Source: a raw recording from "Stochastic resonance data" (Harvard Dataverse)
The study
The authors recorded from isolated rabbit sinoatrial node (heart pacemaker) cells by perforated-patch current clamp, injecting sine-wave or noise currents of different amplitudes while imaging calcium, to examine the role of stochastic resonance.

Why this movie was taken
It is one of forty such recordings, not chosen for what it shows; some may be repeat trials on one cell. No stimulus is given for 0-10 s (frames 1-250), the cell's own baseline; white-noise current, listed as 25 pA, is injected through the patch pipette for 10-20 s (frames 251-500). This timing is from the protocol and consistent with the voltage trace, which is not shown. No drug is listed. Top: calcium indicator fluorescence (dye not recorded), fixed contrast. Bottom: the same field as smoothed dF/F, black 0 to white 0.80, relative to each pixel's slowly varying 25th percentile; movement or focus shifts also appear here. Each 40 ms frame averages 16 camera frames (400 per second, inferred), binned 2x2, so faster events are blurred. Pixel size is unknown. Other cells or debris may be in view; straight horizontal steps or a fine grid are probably camera artefacts.

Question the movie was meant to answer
Does the cell's calcium activity differ between the baseline and the noise period, and if so how?

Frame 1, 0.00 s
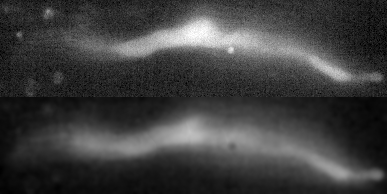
This is a single pacemaker cell from the rabbit sinoatrial node, long and spindle-shaped, with a thick middle that probably holds the nucleus and tapering ends that lie partly out of focus. In such cells, other work describes two coupled oscillators. Membrane currents, including the funny current and L- and T-type calcium currents, drive diastolic depolarisation. Meanwhile the sarcoplasmic reticulum, refilled by SERCA, releases calcium locally through ryanodine receptors, and the sodium-calcium exchanger turns that release into inward current. When threshold is reached, L-type calcium entry triggers release throughout the cell; calcium is then pumped back into the store or extruded.

The first 10 s will show what this cell does unaided. The injected noise then asks whether small random voltage fluctuations help subthreshold signals reach threshold and alter the timing or extent of calcium release.

The cell is already in a high-calcium state: dF/F is raised along nearly its whole length, from the middle to the thin tip, as expected during an action-potential-triggered transient rather than an isolated local release. One frame cannot show whether calcium is rising or falling, or whether the cell beats regularly. The small bright spot beside the cell body is dark in dF/F, so it is probably adherent debris that does not share the calcium change.

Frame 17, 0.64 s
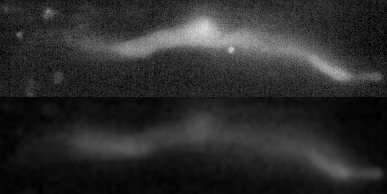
The cell is cycling calcium without any injected current. The first frame caught a transient already falling: calcium reached baseline by about 0.20 s, stayed low at 0.32 s, then rose again, so at least about half a second separates the two transients.

The new release does not begin everywhere at once. It starts at 0.36 s as two small separate sites flanking the thick middle, the one on the thin-tip side stronger. These strengthen and broaden through 0.44 s, while the middle and both ends lag; by 0.48 s calcium is high along the cell, tips included. Such growth from small sites suggests ryanodine receptors recruiting their neighbours. Probably these local releases drove inward sodium-calcium exchange current, and an action potential then recruited the rest. The order fits this better than uneven release after an action potential, but without the voltage trace the second reading is not excluded. The middle's lag would also fit slow calcium entry into a nucleus.

By 0.64 s most of the rise is gone, consistent with rapid SERCA reuptake and extrusion by the exchanger.

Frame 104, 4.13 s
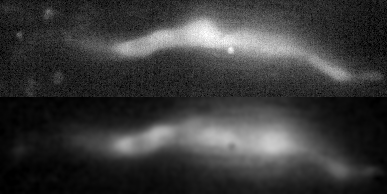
The cell beats on its own throughout this stretch, and local releases build before each beat. Whole-cell transients peak at 1.12, 1.72, 2.28, 2.93 and 3.65 s, 0.56-0.72 s apart. Before most of them, stores on one or both sides of the thick middle fire 0.1-0.2 s ahead of the thin tip and spread, for example on the thin-tip side at 0.88 and 1.56 s. A release in the blunter arm at 1.44 s fades alone, so not every site recruits the rest.

The cycle ending at 3.65 s is the most disorderly. The blunter arm releases strongly at 3.33 s, both flanks and faintly the thin tip follow by 3.41 s, and a bright release appears at the middle's blunter-arm edge at 3.49 s. Calcium stays partly raised until the whole cell rises together, less strongly than usual, as expected if an action potential meets stores that have just been partly emptied.

Calcium is at baseline by 3.89 s. At 4.05 s a segment on the thin-tip side and small spots on the other arm release; by 4.13 s these are bright and patchy while the tips lag. Probably refilled stores fire locally and their exchanger current helps bring on the next beat.

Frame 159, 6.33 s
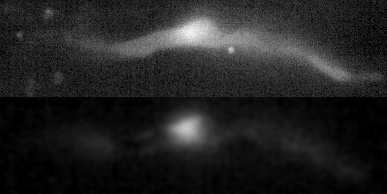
The cell has made three more full beats unaided, then paused with only local releases. Transients peak at 4.17, 4.85 and 5.41 s, each after releases on both sides of the thick middle. The beat at 4.85 s follows a series: small sites in the blunter arm from 4.57 s, stepping toward the middle by 4.65 s, then the thin-tip side from 4.73 s.

From 5.69 to 6.33 s no transient fills the cell, already well beyond the usual 0.5-0.7 s between beats, so the baseline rhythm is irregular. The stores are not silent. Around 5.77-6.01 s a small release in the blunter arm steps toward the middle, while a weaker, broader one on the other side drifts toward the thin tip, as if ryanodine receptors recruit their neighbours briefly and then fail. Calcium clears by 6.09 s; scattered spots return at 6.17 s. Probably these releases are too weak or poorly synchronised for their exchanger current to reach threshold, but voltage is not shown.

By 6.33 s the blunter-arm edge of the thick middle releases strongly while both arms rise faintly, which could mean that depolarisation has already begun.

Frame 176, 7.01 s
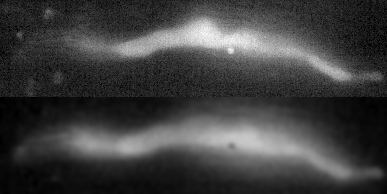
The cell has resumed full beats unaided, and a local release at the edge of its thick middle comes just before each one. The release at 6.33 s is followed one frame later, at 6.37 s, by a whole-cell rise, tips included, which peaks at 6.41 s as one of the strongest of the baseline. Calcium has mostly fallen by 6.57 s and is near baseline at 6.65 s, so reuptake and extrusion remain fast.

The next cycle builds in steps: a weak release on the thin-tip side of the middle at 6.77 s, small spots on both sides at 6.81 s, a stronger release on the blunter-arm side at 6.89 s, then a rise along the whole cell from 6.93 s that peaks at 6.97 s. This could be a wave crossing the middle or separate sites. Probably their exchanger current speeds late depolarisation to threshold, and an action potential synchronises the rest. The strong releases lead the cell-wide rise by only about 0.04 s, and the arms are already faintly raised at 6.33 and 6.89 s, so depolarisation may have begun before them; order alone does not prove cause.

The two transients are about 0.56 s apart, near the earlier rhythm.

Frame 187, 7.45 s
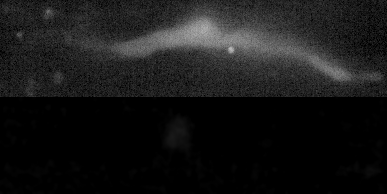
The cell has finished its beat and entered diastole, where its stores release calcium locally but have not yet recruited the rest of the cell. The transient loses more than half its dF/F between 7.01 and 7.09 s and is nearly gone by 7.17 s. A faint remnant lasts in the thick middle to 7.21 s, so slower clearance there, perhaps from a nucleus, remains possible alongside its own releases.

By 7.37 s two separate sites release on either side of the middle, the one in the blunter arm more strongly. That release has almost vanished by 7.45 s, leaving a faint patch slightly nearer the middle, as if a short wave advanced and died. Probably too few neighbouring ryanodine receptors had recovered, or the stores were only partly refilled, about 0.4 s after the beat.

Before the preceding two beats, the strongest local release led into a cell-wide rise within about 0.04 s. This pair is instead fading after 0.08 s, so it has failed to start a beat.

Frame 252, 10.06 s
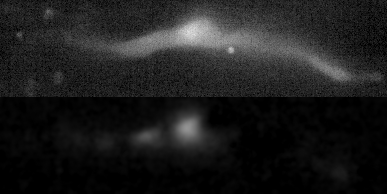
The cell makes three more unaided beats, then ends its baseline with a long pause filled by local calcium waves. Transients peak at 7.62, 8.26 and 8.98 s, with releases on both sides of the thick middle shortly before. Several other releases fade alone, such as the blunter arm's at 7.90 s. Before the 8.98 s beat, a release in that arm starts near the middle at 8.74 s and travels outward over about 0.12 s, and the thin-tip side joins at 8.86 s.

No beat has followed 8.98 s. Two sites release at 9.42 s, one in the blunter arm and one beyond the middle. By 9.58 s the first has stepped inward and the second has broadened toward the thin tip; by 9.70 s the last of the calcium lies across the lower middle, as if the waves met there. The event takes about 0.3 s, longer than a full beat, consistent with ryanodine receptors recruiting neighbours in sequence.

After calcium clears at 9.82 s, a release starts beside the middle on its blunter-arm side at 9.94 s, then strengthens and shifts inward by 10.06 s, with a second patch in that arm. It began before the noise, so noise did not start it.

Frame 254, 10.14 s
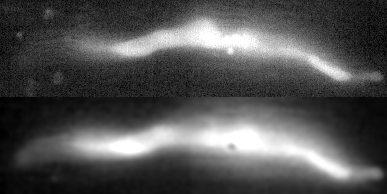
The local release has ended in a full beat, the first of the noise period. By 10.10 s calcium rises along the whole cell within one frame, including the thin tip, which had been quiet. By 10.14 s it is higher still, passing the display's upper limit in both arms. The earlier waves only stepped along part of an arm over about 0.16 s, so this near-simultaneous rise fits an action potential opening L-type channels along the membrane and triggering ryanodine receptors throughout.

The blunter-arm side of the middle, which released first, now rises less than the segments flanking it. Probably its store was partly spent or its receptors refractory, though a nucleus could also blunt the signal.

About 0.16 s separates the first faint release at 9.94 s from the cell-wide rise, and about 0.04 s separates it from the strong release at 10.06 s, a lead much like that before the two baseline beats at 6.37 and 6.93 s. The beat comes about 1.16 s after the last, the longest interval so far. Noise may have helped the cell reach threshold, but the beat needs no such help to explain it.

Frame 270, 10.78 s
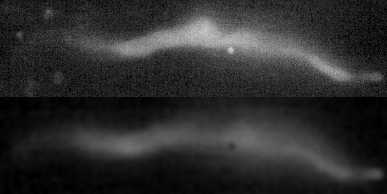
The cell has completed its first beat of the noise period and a second, much weaker one, in the order it used unaided. After 10.14 s, the transient loses more than half its dF/F by 10.26 s and reaches baseline by 10.46 s, so reuptake and extrusion still look as fast as before.

From 10.54 s the store on the blunter-arm side of the thick middle releases again, strongly by 10.58 s, with a weaker rise in the middle itself. By 10.66 s that release has weakened and shifted toward the middle, while calcium rises faintly along both arms, perhaps because depolarisation has begun. The whole cell, thin tip included, peaks together at 10.70 s, which fits an action potential better than a creeping wave, and is falling by 10.78 s.

This peak is only about half that of 10.14 s. Probably the stores had refilled only partly, or many ryanodine receptors were still refractory, after the large transient and the early local release.

The spacing, about 0.56 s, is close to the baseline rhythm, so nothing here yet requires an effect of noise.

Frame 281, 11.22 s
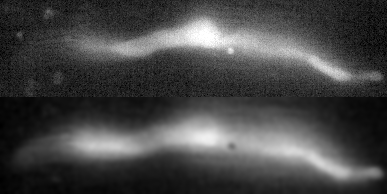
The cell has run another full cycle, this time with a clear view of a local release spreading before the beat. Calcium is almost at baseline by 10.86 s after the weak transient.

After a quiet diastole, a store in the blunter arm beside the thick middle releases by 11.06 s, with a weaker site across the middle. By 11.14 s the first release has spread both ways, toward the blunter end and to the middle's edge, as expected when ryanodine receptors recruit neighbours. By 11.18 s calcium is raised out to the thin tip, far ahead of either front, so an action potential probably synchronised the rest.

At 11.22 s the site that fired first rises less than its flanks, while the middle, mostly unspent, is brightest. This favours local store depletion or refractoriness over a nucleus blunting the signal. The roughly 0.5 s spacing still resembles baseline.

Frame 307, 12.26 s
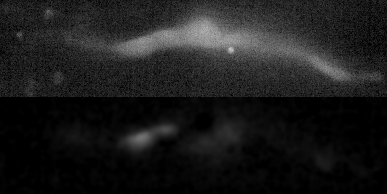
The cell has completed another full beat and is back in diastole, releasing calcium locally without yet recruiting the rest. A brief spot in the blunter arm beside the thick middle at 11.46 s fades alone. The thin-tip side then takes the lead, building from 11.54 to 11.62 s; by 11.66 s a site in the blunter arm joins, and by 11.70 s calcium is raised along the whole cell. The blunter arm beyond the early spot, quiet until the beat began, rises most, as expected if its store was still loaded. This fits the earlier depletion or refractoriness idea and suggests that no single site paces the cell.

Calcium is near baseline by 11.94 s, so clearance is still fast. A small spot beside the middle at 12.02 s shifts toward the thin tip as a weak, broad release by 12.10 s and nearly vanishes by 12.18 s; probably those stores were only partly refilled. At 12.26 s the blunter arm releases in two adjoining patches, with a faint rise across the middle.

The last beat peaked at 11.74 s, about 0.5 s after its predecessor, so the next is not yet late by this cell's standards.

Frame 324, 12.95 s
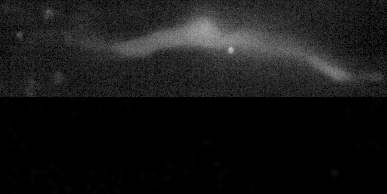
The cell has completed another full beat, then made a local release that failed to bring on the next. The release at 12.26 s is followed within one frame by a cell-wide rise at 12.30 s, which peaks at 12.34 s as the strongest transient yet, about 0.60 s after the previous one. Its lead site, in the blunter arm, rises about as strongly as the thin-tip side, so this brief release hardly depleted it. Calcium is nearly at baseline by 12.59 s, with a faint remnant in the thick middle, as after the beat at 6.97 s, which again suggests slower clearance there.

By 12.79 s the blunter arm releases, and at 12.83-12.87 s stores on both sides of the middle are active, yet the cell is silent at 12.95 s and no beat occurred. These releases are about as strong as the one at 12.26 s, so visible release alone does not predict a beat; probably membrane voltage, which noise can push either way, also matters. Baseline had similar failures, so an effect of noise remains unproven.

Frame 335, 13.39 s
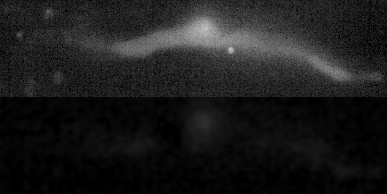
The cell has fired another full beat, this time with little visible local release beforehand. At 13.03 s there is only a small, weak spot in the blunter arm beside the thick middle and a barely raised area across from it. At 13.07 s calcium is already faintly up along the whole cell, thin tip included, and brightest at the middle's blunter-arm edge; by 13.11 s it is high everywhere. Such a fast, uniform rise fits an action potential triggering release from well-refilled stores, about 0.77 s after the last beat. Membrane currents probably carried more of the final depolarisation here, and a noise-driven push to threshold is possible, but voltage is not shown.

Calcium drops by more than half between 13.15 and 13.23 s and is almost cleared by 13.39 s. A round remnant outlasts the rest in the bulge of the thick middle, strengthening the case for a slowly clearing nucleus there, alongside nearby stores that release on their own.

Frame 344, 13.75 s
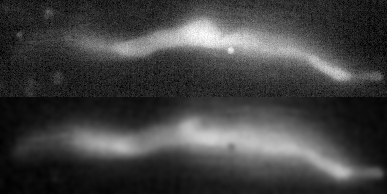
The cell has built its next beat from local releases near its thick middle, and calcium is still rising at 13.75 s. After a brief quiet diastole, two weak spots appear on opposite edges of the bulge by 13.55 s. By 13.59 s they are gone, while the blunter arm releases strongly and the thin-tip side weakly; both broaden through 13.67 s. Calcium may have travelled outward in both directions, or separate stores may have fired. By 13.71 s calcium is high out to both ends, as an action potential would produce.

The blunter-arm lead site now rises less than its flanks, again fitting a partly spent store or refractory receptors. The rounded top of the bulge rises in step with the rest but reaches less than its bright edge, so this beat shows no slow filling; a smaller rise could still reflect a nucleus with active stores around it.

The onset comes about 0.6 s after the last, within the baseline range, so this visibly led beat does not require help from noise.

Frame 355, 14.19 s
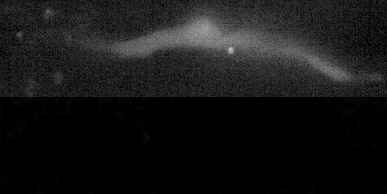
The cell has cleared its beat and is in a quiet diastole, with no visible local release leading toward the next one. Calcium falls by more than half between 13.75 and 13.83 s and is almost gone by 13.95 s, so SERCA and the exchanger still work at about the earlier pace.

A small spot in the blunter arm beside the bulge stands out at 13.91 s, fades by 13.95 s and is gone by 14.03 s. It lies near the segment that released early and rose least in the beat; perhaps its receptors recovered first, but a pocket of slower clearance is also possible. The bulge itself keeps no round remnant this time, which weakens the case for a slowly clearing nucleus.

From 14.03 to 14.19 s the stores stay silent. About 0.48 s after the last cell-wide rise, this is slightly later than most first releases, but not long enough to call the beat delayed or to implicate noise.

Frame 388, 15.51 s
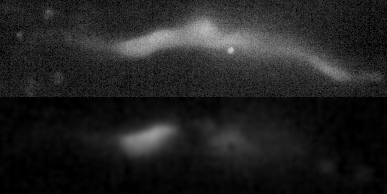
The cell has made two more full beats and is starting on a third. At 14.23 s weak sites appear on either side of the thick middle; both are strong by 14.27 s, calcium reaches the thin tip at 14.31 s and peaks throughout at 14.35 s. The thin-tip side, which led with the blunter arm, rises least, again as expected of a partly spent store. A release in the blunter arm from 14.67 to 14.75 s then fades alone.

The next beat is led from the thin-tip side, weakly at 14.87 s and broadly by 14.95 s, with a smaller release in the blunter arm while the bulge between them stays dark. Calcium is high out to both ends by 15.03 s, as an action potential would produce. The bulge joins last: its blunter-arm edge becomes bright, while its rounded top reaches only about 80% of the cell's mean rise, compatible with a nucleus beside active stores.

Calcium nears baseline by 15.27 s, and the stores stay silent through 15.43 s. At 15.47 s the blunter arm begins to release, strongly by 15.51 s, with the thin-tip side weak. The rest has barely risen, so a beat is not yet evident. The two beats are about 0.68 s apart, as at baseline.

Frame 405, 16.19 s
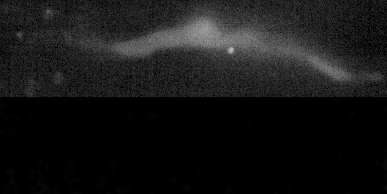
The cell has completed the beat that followed the 15.51 s release, then made a local release that failed to recruit the rest. Calcium is high along the whole cell by 15.55 s and peaks at 15.59 s, brightest in the middle and on its thin-tip side, while the lead site in the blunter arm rises somewhat less, again fitting a partly spent store. The transient is mostly gone by 15.75 s and near baseline by 15.87 s, with a faint remnant in the bulge.

At 15.99 s both sides of the middle release weakly. By 16.07 s the thin-tip side has gone dark while the blunter-arm store is still active, more weakly than at 15.51 s. By 16.19 s the whole cell is silent, and no beat occurred. Probably the partly refilled sites, firing out of step, gave too little exchanger current, or membrane voltage was too negative. Calcium now sits at or below its baseline reference everywhere, consistent with continued extrusion through a longer diastole. Similar failures occurred without noise, so this one cannot be pinned on it.

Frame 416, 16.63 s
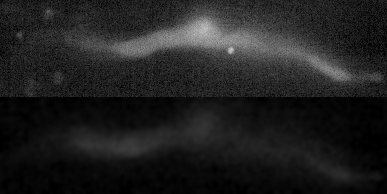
The cell has fired the delayed beat, again with little visible local release beforehand. At 16.27 s the blunter arm shows only a small weak spot and the thin-tip side a faint, broad rise; by 16.35 s a dim spot beside the bulge is the clearest release left. At 16.39 s calcium is moderately up along the whole cell at once, and by 16.43 s it is high along both arms and the middle, as an action potential would produce. After a failed release at 12.83 s, the cell did the same, so membrane currents probably carried much of the final depolarisation. Noise could have helped, but voltage is not shown.

The rounded top of the bulge is still dark at 16.39 s beside its bright edge, catches up by 16.43-16.47 s and keeps a faint remnant at 16.63 s, reviving the slow-nucleus idea. The blunter arm stays slightly higher too, so slow clearance is not unique to the bulge.

This beat follows the last by about 0.84 s, long for the noise period so far, but baseline had intervals of about 1.0 and 1.16 s, the second ending just after noise began.

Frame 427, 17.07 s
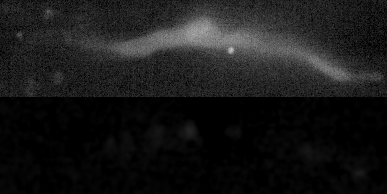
The cell is in another diastole in which its stores release calcium in turn without yet recruiting the rest. As the last transient clears, a faint remnant lingers in the bulge at 16.71 s, again compatible with a slowly clearing nucleus. By 16.79 s the thin-tip side of the middle releases, only about 0.36 s after the last cell-wide rise. The release broadens toward the bulge by 16.87 s with a faint rise in the blunter arm, then almost vanishes by 16.91 s. Probably the stores were only partly refilled, as after the beat at 6.97 s.

At 16.95 s a compact release appears in the blunter arm beside the middle while the rest of the cell is at or below its reference. By 16.99 s it has moved outward along the arm, away from the middle, and it fades by 17.07 s. A weak spot then lies at the bulge's edge; since the earlier release moved the other way, this is probably a separate site.

No beat is visible 0.64 s after the last cell-wide rise, which is still within this cell's usual range. Successive weak releases probably give too little synchronised exchanger current, and baseline had similar failures, so noise need not be responsible.

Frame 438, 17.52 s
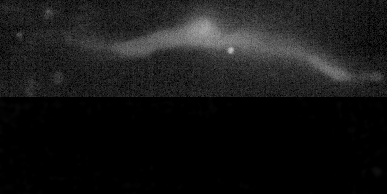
The cell has fired a full beat with only weak release before it. From weak spots on either side of the bulge at 17.07 s, calcium rises faintly along the whole cell at 17.11 s, with the rounded top of the bulge still dark, and is high along both arms and the thin tip by 17.15 s, as an action potential would produce. This beat came about 0.76 s after the last. As at 13.03 and 16.35 s, the preceding release was weak, so membrane currents probably supplied much of the final depolarisation. Noise could have helped, but voltage is not shown.

The blunter arm, which released at 16.95-16.99 s, first rises less than the thin-tip side and has nearly caught up by 17.23 s, so its receptors were perhaps still recovering.

Calcium falls by more than half from its 17.19 s peak by about 17.31 s. The bulge, late at 17.11 s, keeps a faint round remnant at 17.43 s, again favouring a slowly exchanging nucleus. By 17.52 s the stores are silent, as expected early in diastole.

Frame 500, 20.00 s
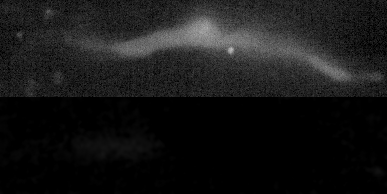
The cell makes two more beats, then its longest pause, and ends on a weak, staggered beat. Transients peak at 17.88 and 18.40 s, both after releases that began on the thin-tip side. From about 18.80 to 19.44 s only local activity follows: a broad release on the thin-tip side, scattered spots at 18.92-19.16 s with a very faint rise along the cell, then at 19.28-19.40 s a compact release in the blunter arm and a broader one on the thin-tip side around a dark middle.

After silence at 19.52 and 19.60 s, the bulge and its thin-tip side release strongly by 19.68 s. The thin tip is already rising, so an action potential may have begun. Calcium is raised throughout by 19.76 s, but the middle peaks near 19.72 s and the blunter arm at 19.80 s, and the peak is among the lowest of the recording. Perhaps the repeated local releases had kept the stores from filling. The blunter arm alone keeps a faint trace at 20.00 s; the early, weak bulge leaves none.

This beat came about 1.3-1.4 s after the last, longer than any baseline interval. Changing lead sites, failed releases and pauses occur as at baseline, so the pause cannot be pinned on noise.

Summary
This rabbit sinoatrial node cell makes its own rhythm: SR stores release calcium locally during diastole, and cell-wide transients follow that probably mark action potentials. It beat without stimulus from the start, with a cell-wide rise by 0.48 s. Stores in the blunter arm, at the edge of the bulge and on the thin-tip side released at different times, usually 0.04-0.16 s before a cell-wide rise (6.33, 6.89, 9.94, 11.06 s). Other releases faded without a prompt beat (5.77, 9.42, 12.83, 16.03 s), about equally often before and during noise. Earlier work in these cells describes the same pattern: some local releases die out, others merge into the action-potential transient (PMC3695077). At 13.07, 16.39 and 17.11 s, calcium rose along the whole cell after only weak release, so membrane currents probably carried more of the depolarisation. Transients halved in about 0.09 s and fell to a tenth in about 0.19 s in both periods, as expected from SERCA and exchanger activity.

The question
Partly answered: beat rate does not visibly change, but beats under noise start from less local release. There are 14 whole-cell beats before noise (0.52-8.98 s, besides the one already falling at the start) and 15 during it (10.14-19.80 s). The median interval is about 0.62-0.64 s in both. Long intervals occur in both: 1.0 s (5.41-6.41 s) and 1.16 s (8.98-10.14 s, almost wholly baseline), then 1.3-1.4 s under noise (18.40-19.80 s). Mean peak height is the same (0.55). Local calcium summed over the 0.12 s before the cell-wide rise is roughly halved under noise, and regions tend to rise more together (timing spread about 10 against 20 ms), though that second difference is not statistically secure. Noise may lift the membrane to threshold with less help from the exchanger. A slow drift in the cell is an alternative: resting fluorescence fell about 8%, and the difference weakens when only the later baseline beats are compared. One trial without voltage or a return to baseline cannot decide.

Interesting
1. The site that releases first usually rises less in the following beat: below its usual share in 26 of 29 beats, and in all 23 with a strong lead, by about 19% (10.14, 11.22, 13.75, 14.35 s; hardly at 12.34 s). Its store may be partly spent or its ryanodine receptors refractory. Moderate to high confidence in the pattern. Test by imaging store calcium alongside cytosolic calcium.

2. A longer pause does not reliably give a stronger beat. The beats at 6.41 and 10.14 s, after 1.0 and 1.16 s, are among the strongest, but 12.34 s is the strongest after only 0.60 s, and 19.80 s, after the longest pause, is among the weakest. Local releases during that pause perhaps drained the stores. Low confidence. Test by pacing at set intervals, with caffeine to measure store load.

3. The rounded bulge rises about a third less than the rest and clears more slowly after nearly every beat (time constant about 0.10 against 0.075 s); in some beats it is still dark when its edges are bright (14.99, 16.39, 17.11 s). Nuclei of rat ventricular myocytes behave similarly, with delayed, slower transients (PMC6373492). A nucleus beside active stores is likely, though the thin tip also clears slowly. Moderate confidence. Test with a nuclear stain and confocal calcium imaging.

